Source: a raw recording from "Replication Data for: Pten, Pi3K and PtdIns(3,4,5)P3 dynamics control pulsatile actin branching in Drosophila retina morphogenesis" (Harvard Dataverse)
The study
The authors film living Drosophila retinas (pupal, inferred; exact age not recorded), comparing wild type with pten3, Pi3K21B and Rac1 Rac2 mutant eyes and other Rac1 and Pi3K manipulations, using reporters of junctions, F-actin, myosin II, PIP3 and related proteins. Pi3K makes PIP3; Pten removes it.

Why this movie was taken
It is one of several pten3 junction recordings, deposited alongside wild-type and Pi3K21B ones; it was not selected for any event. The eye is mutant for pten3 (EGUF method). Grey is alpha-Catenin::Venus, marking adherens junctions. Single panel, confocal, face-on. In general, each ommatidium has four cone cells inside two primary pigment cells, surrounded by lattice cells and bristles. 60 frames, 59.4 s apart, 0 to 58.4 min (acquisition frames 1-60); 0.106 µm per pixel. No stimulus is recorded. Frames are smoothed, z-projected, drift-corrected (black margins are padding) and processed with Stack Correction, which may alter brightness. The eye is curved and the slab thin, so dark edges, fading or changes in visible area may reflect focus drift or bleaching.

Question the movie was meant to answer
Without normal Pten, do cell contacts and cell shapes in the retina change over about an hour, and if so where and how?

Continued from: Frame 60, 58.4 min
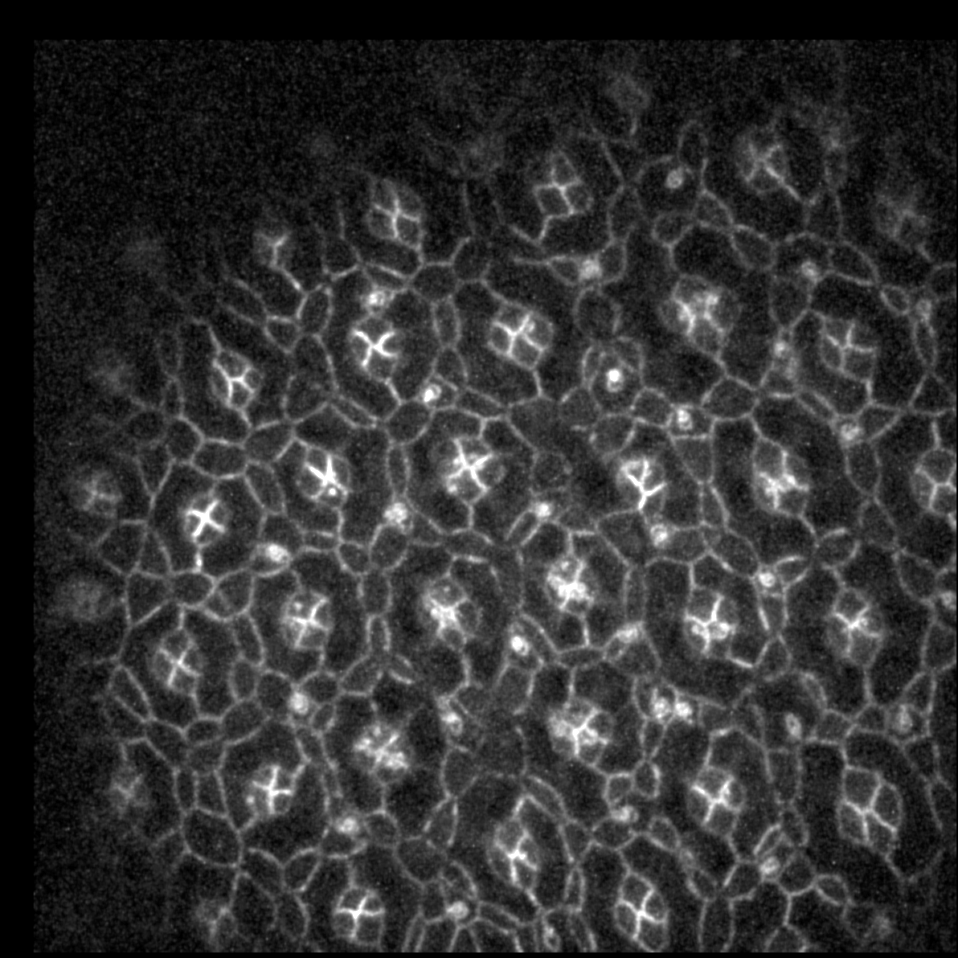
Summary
The retina is an epithelium coupled by adherens junctions, marked here by α-Catenin::Venus. Actomyosin pulls on these junctions and protrusive actin can extend them; excess PIP3 after Pten loss might favour protrusion. Cell types were already set at 0 min, with α-Catenin-rich cone groups, paired primaries and an uneven lattice, doubled in places. The overall layout held for 58.4 min, but local contacts did not stay fixed.

Beside an ommatidium with a cross-shaped cone group, a slender and a hexagonal lattice cell lost their contact by 17.8–19.8 min. The polygonal cell above and the primary then built a new one, up to about 3 µm at 34.6–35.6 min. It closed by 49.5–51.5 min, and the original pair rejoined by 53.5 min. The slender cell's apex fell from about 18 to 10 µm² and recovered to about 15 µm². A second lattice contact nearby was lost by 21.8–23.8 min and regained by 47.5 min, while a small triangular cell beside it was compressed from about 9 to 5 µm².

The primary–primary seam beneath the cross gained α-Catenin at 14–20 min, was weakest at 30.7 min, and from about 35 min stayed near twice the lattice level with only brief dips. Tension and protrusion are likely causes, but neither was imaged. Central fading around 10.9–16.8 min and peripheral losses after 22.8 min fit focal drift over a domed eye.

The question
Yes: without normal Pten, contacts and shapes change within an hour, in particular places. Lattice contacts shrink to points, exchange neighbours and return (15.8–53.5 min), lattice apices shrink or grow by 40% or more, and at least one primary seam redistributes α-Catenin. The tissue as a whole does not reorganise.

Whether this is abnormal is not settled. In one wild-type recording with the same reporter, lattice cells change apical area by a similar typical amount over ten minutes (about 14%, against 13% here), and contacts also shrink to points. Stage and focus were not matched, so this only shows that fluctuation alone is not evidence of a Pten effect. Doubled lattice rows also occur in that wild-type eye, and normal early pupal eyes have several lattice cells between ommatidia before rearrangement and cell death thin them (PMC2895643). The uneven lattice therefore cannot be credited to Pten loss from this movie. PIP3, myosin and F-actin reporters with stage-matched, focus-corrected tracking are needed.

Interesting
First, a neighbour exchange reversed within about 35 minutes, and the slender cell was smallest when the new contact was longest. Its own contraction and relaxation may open and close the exchange. Confidence is high for the contact changes, low for cause. Imaging myosin II and PIP3 with α-Catenin would show which leads.

Second, one primary seam formed an α-Catenin patch that moved outward by about 1.2 µm and persisted. It could be junction material flowing under tension. Confidence is high for the enrichment, low for cause. Imaging myosin II and cutting the seam by laser would test it. A second seam's rise at 50.5–51.5 min was small and uncertain.

Third, one cone group's central contact fluctuates: about 0.5–0.8 µm near 28–32 min, an X from about 33 to 49 min, then about 0.7–0.9 µm in most later frames. In other work cone cells exchange neighbours over about 10 h, passing through a four-way stage (PMC8180261), so an X may be a normal stage, not a stalled exchange. A few three-armed groups may differ in cone number or depth. Full-depth stacks with a cone-nucleus marker, followed for hours, would separate these.

